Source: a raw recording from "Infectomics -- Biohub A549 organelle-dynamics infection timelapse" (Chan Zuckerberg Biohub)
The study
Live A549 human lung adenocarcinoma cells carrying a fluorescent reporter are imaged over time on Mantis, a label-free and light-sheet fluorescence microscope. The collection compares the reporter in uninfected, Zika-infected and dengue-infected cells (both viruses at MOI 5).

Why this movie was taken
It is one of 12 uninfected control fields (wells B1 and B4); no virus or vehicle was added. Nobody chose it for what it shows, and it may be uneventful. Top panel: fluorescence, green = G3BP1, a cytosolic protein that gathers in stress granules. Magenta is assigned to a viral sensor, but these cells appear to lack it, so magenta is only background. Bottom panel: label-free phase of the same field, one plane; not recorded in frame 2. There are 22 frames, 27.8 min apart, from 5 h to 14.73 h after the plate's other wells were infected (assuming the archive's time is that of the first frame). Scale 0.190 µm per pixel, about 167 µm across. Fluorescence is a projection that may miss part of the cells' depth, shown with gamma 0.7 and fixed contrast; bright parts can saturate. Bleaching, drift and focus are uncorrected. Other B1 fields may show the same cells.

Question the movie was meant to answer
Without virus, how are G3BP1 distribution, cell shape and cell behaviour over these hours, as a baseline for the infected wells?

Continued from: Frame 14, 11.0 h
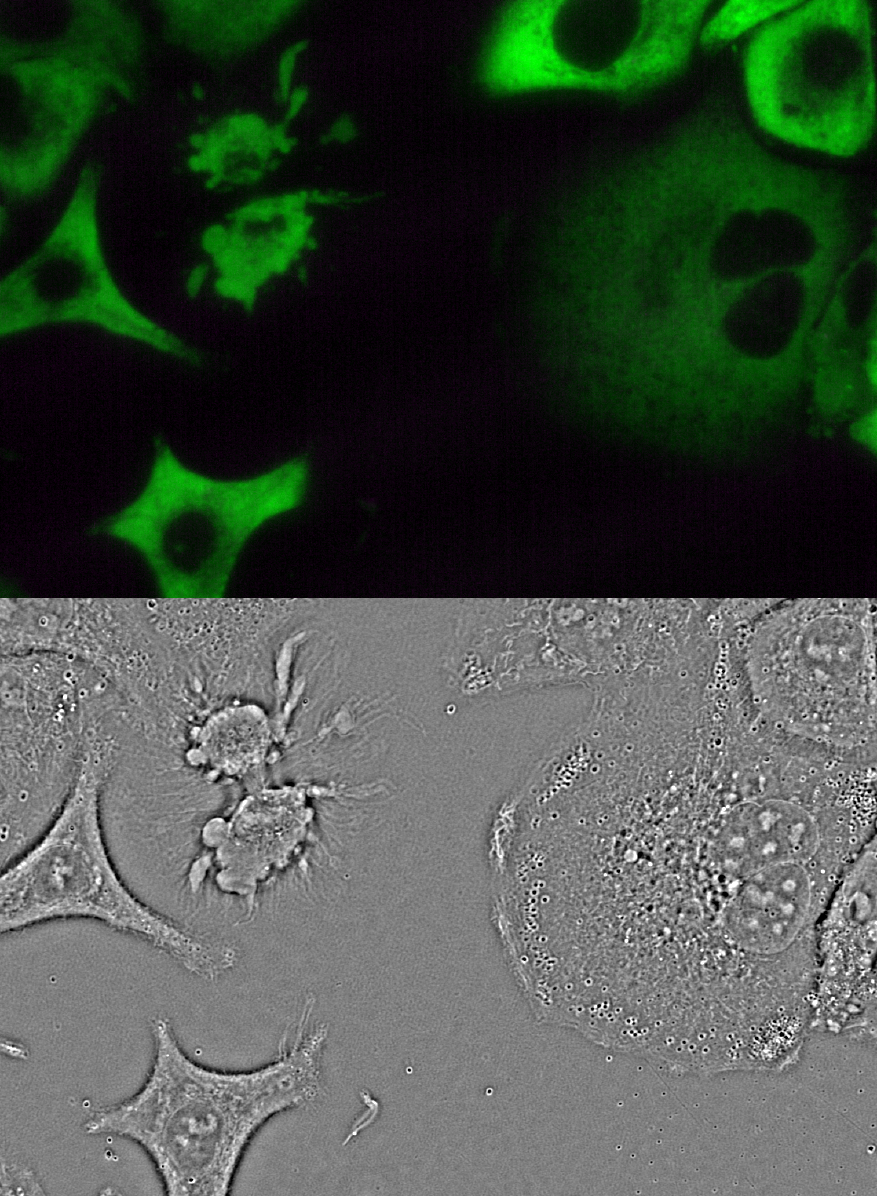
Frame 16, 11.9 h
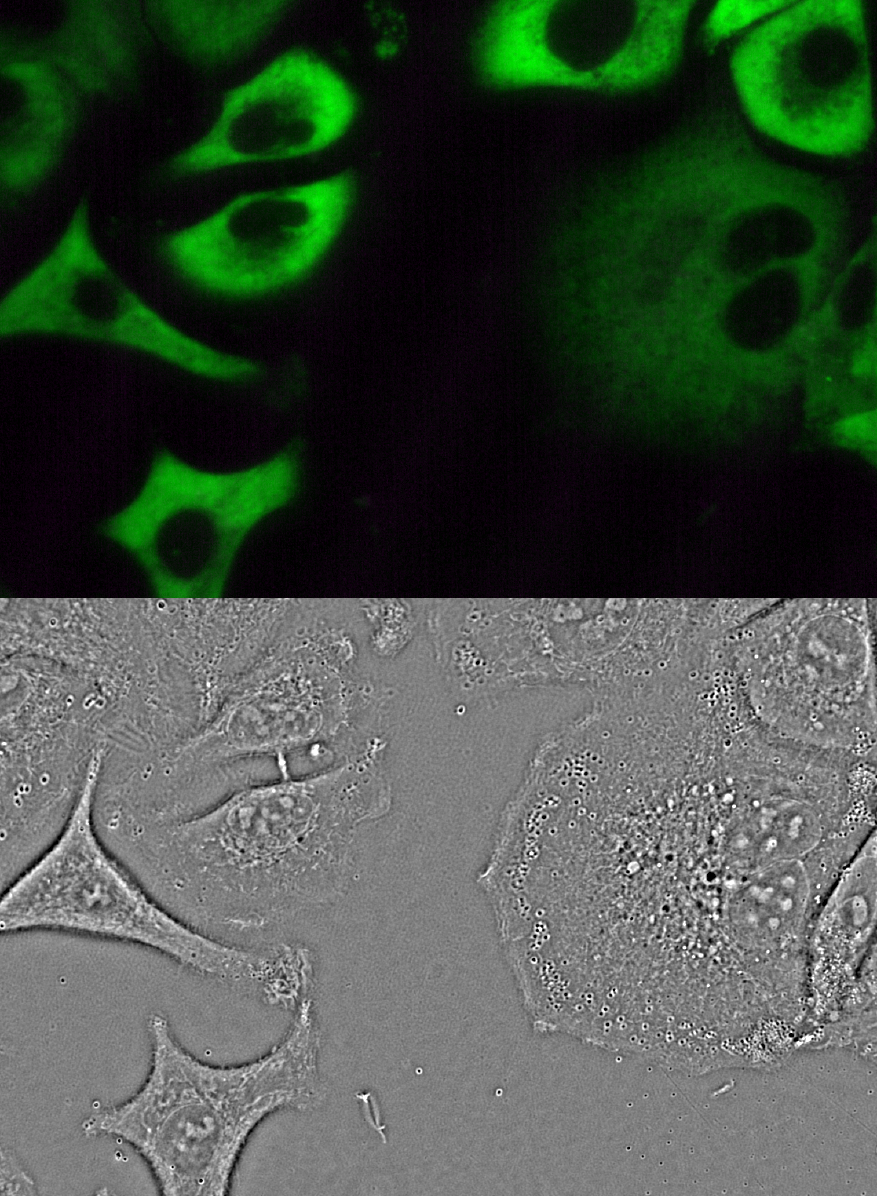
The two daughters leave mitosis quickly, flattening and rebuilding nuclei by 11.5 h. Each nucleus again excludes G3BP1, so new envelopes have probably sealed around the chromatin; their indented, lobed outlines suggest nuclei still smoothing out. The blebs are gone and broad lamellae refill much of the old footprint, as Rac-driven spreading probably replaces cortical contraction. The daughters now look similar in size, so the earlier inequality was probably uneven spreading. A short, bright strand still spans the gap at 11.9 h, probably the intercellular bridge, so abscission probably remains incomplete. Their stronger G3BP1 signal probably reflects flattening into the imaged depth, since synthesis would be slower. It is diffuse, so these daughters complete mitotic exit without visible stress granules.

The upper compact cell extends its right arm, forming a ruffled tip by 11.5 h that meets the lower cell's arm by 11.9 h. G3BP1 is faint there, fitting thin sheets. The lower cell's nuclear dot persists.

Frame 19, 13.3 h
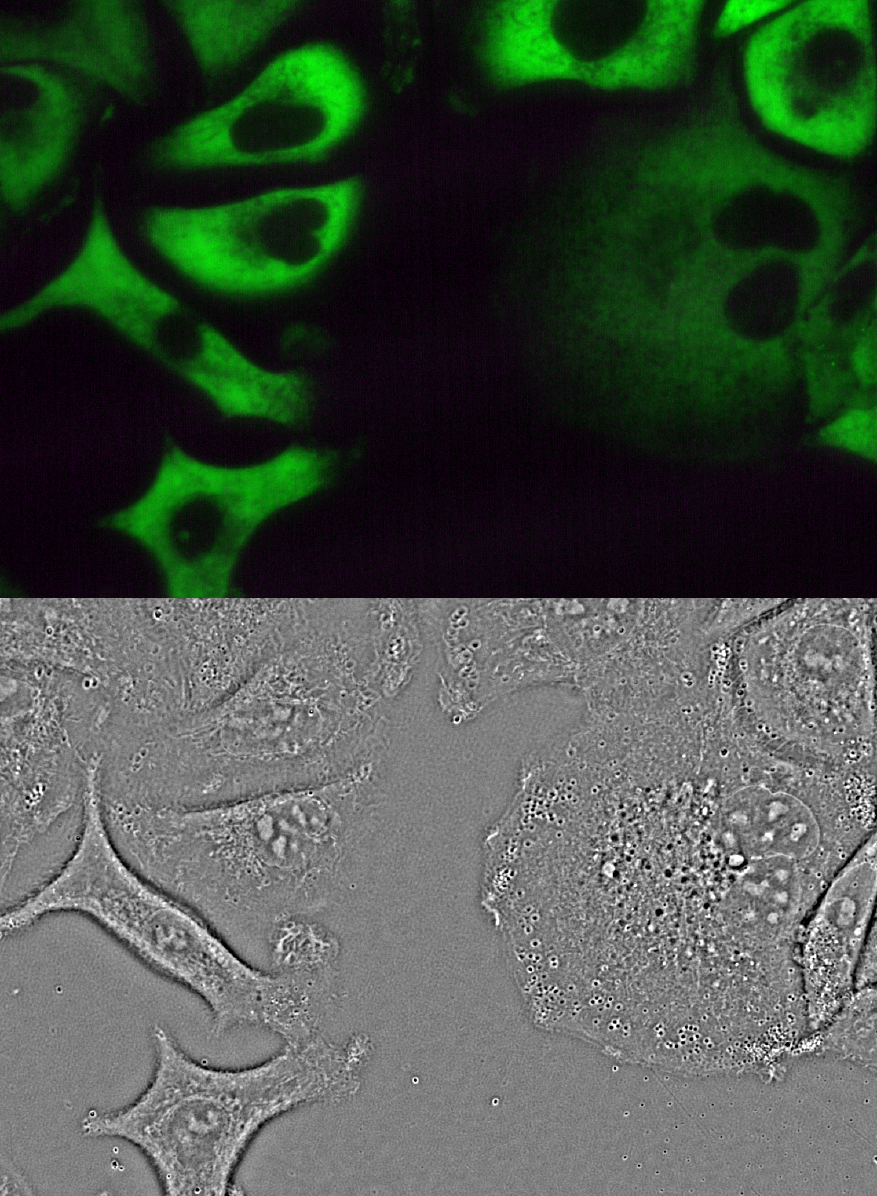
The upper compact cell now turns protrusion into real movement: its nucleus travels about 18 µm toward the right arm while the rear thins into a tail, so the cell becomes polarised. The arm stays at or near the lower cell's arm through 12.9 h, then broadens into a ruffling fan by 13.3 h. Contact clearly does not make it retreat. Probably, front adhesions anchor the cell while myosin contraction brings the nucleus forward. Its upper arm blunts by 12.9 h, then refills along the same line, supporting guidance by tethers.

The daughters probably completed abscission by 12.4 h, when the bridge was no longer visible; only a small bright body, possibly a midbody remnant, lay near the gap. Both have spread, with prominent nucleoli; the upper nucleus has smoothed while the lower remains indented.

G3BP1 stays diffuse in the cytoplasm. The lower compact cell's nuclear dot looks larger, still isolated and therefore unlike a stress response.

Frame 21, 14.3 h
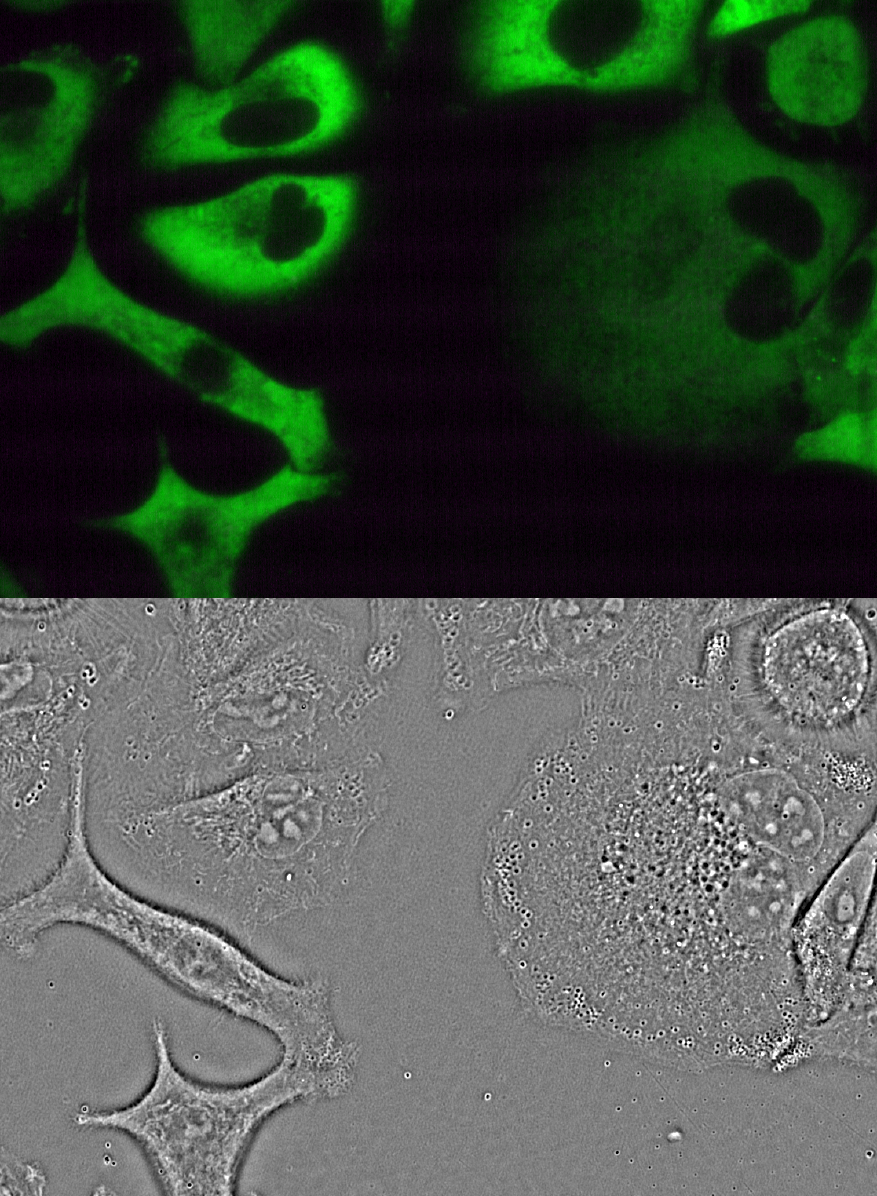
A second cell, the bright one above the giant cell's nuclei, enters mitosis. By 13.8 h it has drawn in its edges, its nucleolus is no longer visible in phase and G3BP1 is beginning to fill the nuclear area, so the envelope is probably already failing. By 14.3 h it is a smooth ball about 18 by 20 µm, ringed by radiating fibres. G3BP1 fills it without a clear nuclear void, though no chromosome plate is resolved. Its signal dims as it rounds, as the first mitotic cell's did, and the reverse of the daughters' brightening as they flattened. Mass moving out of the imaged depth probably explains all three.

A dim flat cell at the upper margin, beside the left-margin cell, also appears to round up. It still has a nucleus at 13.8 h, but by 14.3 h only a curved edge remains in view, with long fibres radiating over its former footprint. Mitotic rounding is likely, though most of the cell is out of view.

The upper compact cell's nucleus advances about 9 µm more. Its front bends toward the lower cell's arm until their tips meet in a shared ruffling zone, while its upper arm thins to a thread. The lower cell's nuclear void fades although the cell keeps its arms: overlying cytosol or focus is likelier than envelope breakdown.

The lower daughter's nucleus remains deeply indented. A few small dots persist in the dim cell beside the giant cell, but elsewhere G3BP1 shows no stress-granule response.

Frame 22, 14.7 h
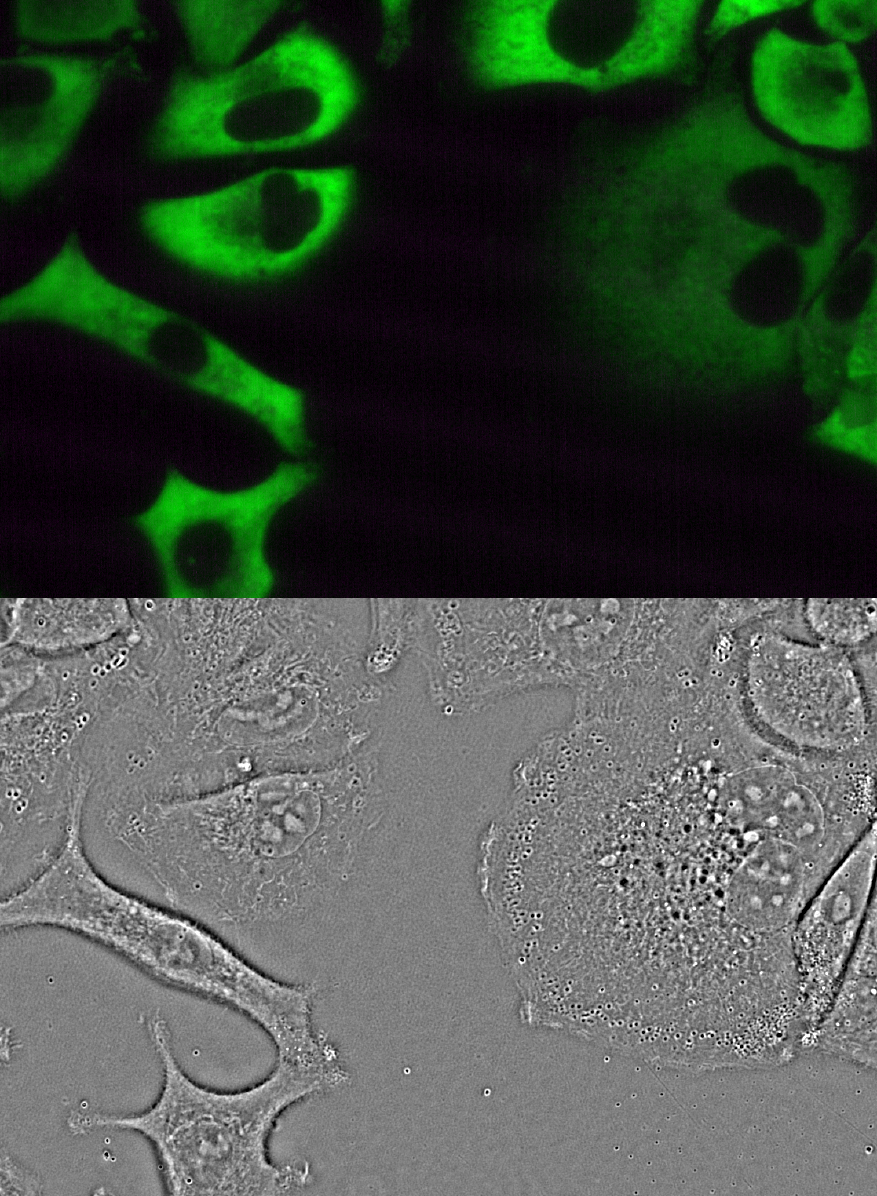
The second mitotic cell has probably divided within this interval. The single ball of 14.3 h is now a broader, flat-topped cell, with a new rounded partner above it that is partly out of view. A small, irregular G3BP1-poor patch in the lower body probably marks chromatin or a reforming nucleus. Its radiating fibres are less evident and G3BP1 is brighter, matching the first daughters as they respread, though no furrow was caught. The cell that rounded at the upper margin also returns, as a flat-sided body with a bleb-like bulge at its corner, partly refilling its old footprint. It too may be a daughter, but no partner is in view.

The upper compact cell stalls: its nucleus slips back about 6 µm and its front narrows, but phase still shows the arms meeting in the ruffling zone. The lower cell sprouts a ruffle on its right flank. Its sharp nuclear void returns, confirming an intact envelope; the isolated dot lies within it, so a nuclear fold or intranuclear condensate remains possible. Thin arms and the giant cell's lamella look dimmer in G3BP1 yet persist in phase, so the fluorescence depth probably shifted.

G3BP1 ends mostly diffuse and cytoplasmic: this baseline includes motility and division without an evident stress-granule response.

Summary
These A549 cells keep G3BP1 dissolved in the cytosol and ready to condense if translation stalls. Over 5.0–14.7 h it stays mostly diffuse and largely out of intact nuclei while the cells crawl and divide.

Two compact cells build competing arms. The lower one pulls back by 5.9 h, regains its position by 8.7 h, and reverses its leading edge repeatedly between 6.4 and 10.1 h. The upper one meets its neighbour's arm by 11.9 h, moves its nucleus about 18 µm forward by 13.3 h and a further 9 µm by 14.3 h, then slips back about 6 µm. Local actin assembly and myosin contraction probably drive both behaviours.

The round, well-spread cell loses its nuclear boundary by 10.6 h and cleaves by 11.0 h. Its daughters rebuild nuclei by 11.5 h, keep a probable bridge at 11.9 h and lose it from view by 12.4 h. Adhesive fibres mark the mother's footprint, which the daughters refill, as in other cultured cells (PMC7614879). A second cell rounds by 14.3 h and has probably divided by 14.7 h. Two cells cut by the field's margins also round on radiating fibres, at 6.9 h and 14.3 h, and return within a frame; they were probably in mitosis. The giant binucleate cell ruffles but stays put.

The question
The movie answers partly. Without virus, G3BP1 is mostly diffuse and cytoplasmic in flat, crawling and dividing cells (5.0, 7.3, 10.6, 11.9 and 14.7 h), filling the cell only when the nuclear envelope opens. Shapes range from concave and contractile to broadly flat, and no cell clearly dies. Rounding on retraction fibres for about half an hour is part of normal division here, so it should not be scored as virus damage by itself. Infected wells are better judged by new, multiple cytoplasmic foci than by brightness, which changes with rounding, thickness and focus. Diffuse G3BP1 there would not prove an absent infection or response, because Zika virus is known to limit stress granule assembly (PMC6613768).

Limits are few cells, blank 5.5 h data, 28-minute sampling, incomplete depth, and an abrupt drop in background in both fluorescence channels between 10.6 and 11.0 h, which makes brightness hard to compare across it. Foci are not strictly absent: the dim cell beside the giant cell carries a few tiny dots from 5.0 h to the end, the brightest cell has a speck at its nuclear rim at first, and a cell tip or fragment is dotted at 11.9 h.

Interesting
1. The lower compact cell keeps an isolated G3BP1 dot over its nucleus from 7.8 to 14.7 h; the nucleus was largely out of view from 5.9 to 7.3 h, so its onset is unknown. It could be cytosol in a nuclear fold or an intranuclear condensate. Persistence is fairly certain, location is not. Confocal sections with lamin and poly(A) RNA staining would decide, and photobleaching would show whether it exchanges with the cytosol.

2. The upper compact cell regrows an arm along its own retraction fibres (9.6–10.1 h), and its front persists after touching its neighbour. Tethers may store directional memory, and contact repulsion may be weak. Confidence is moderate for guidance and low for repulsion, from one pair. Laser-cutting the fibres, and scoring many collisions, would test these.

3. The giant cell's droplet-like vesicles, already mostly peripheral at 5.0 h, look more clearly separated as a belt near its rim by 14.7 h, while darker granules become prominent beside its nuclei. Microtubule motors may sort organelles by type. Confidence is low to moderate for the rearrangement and low for the mechanism, since the shift is modest and focus changes. Lipid and lysosome dyes with nocodazole would test it.

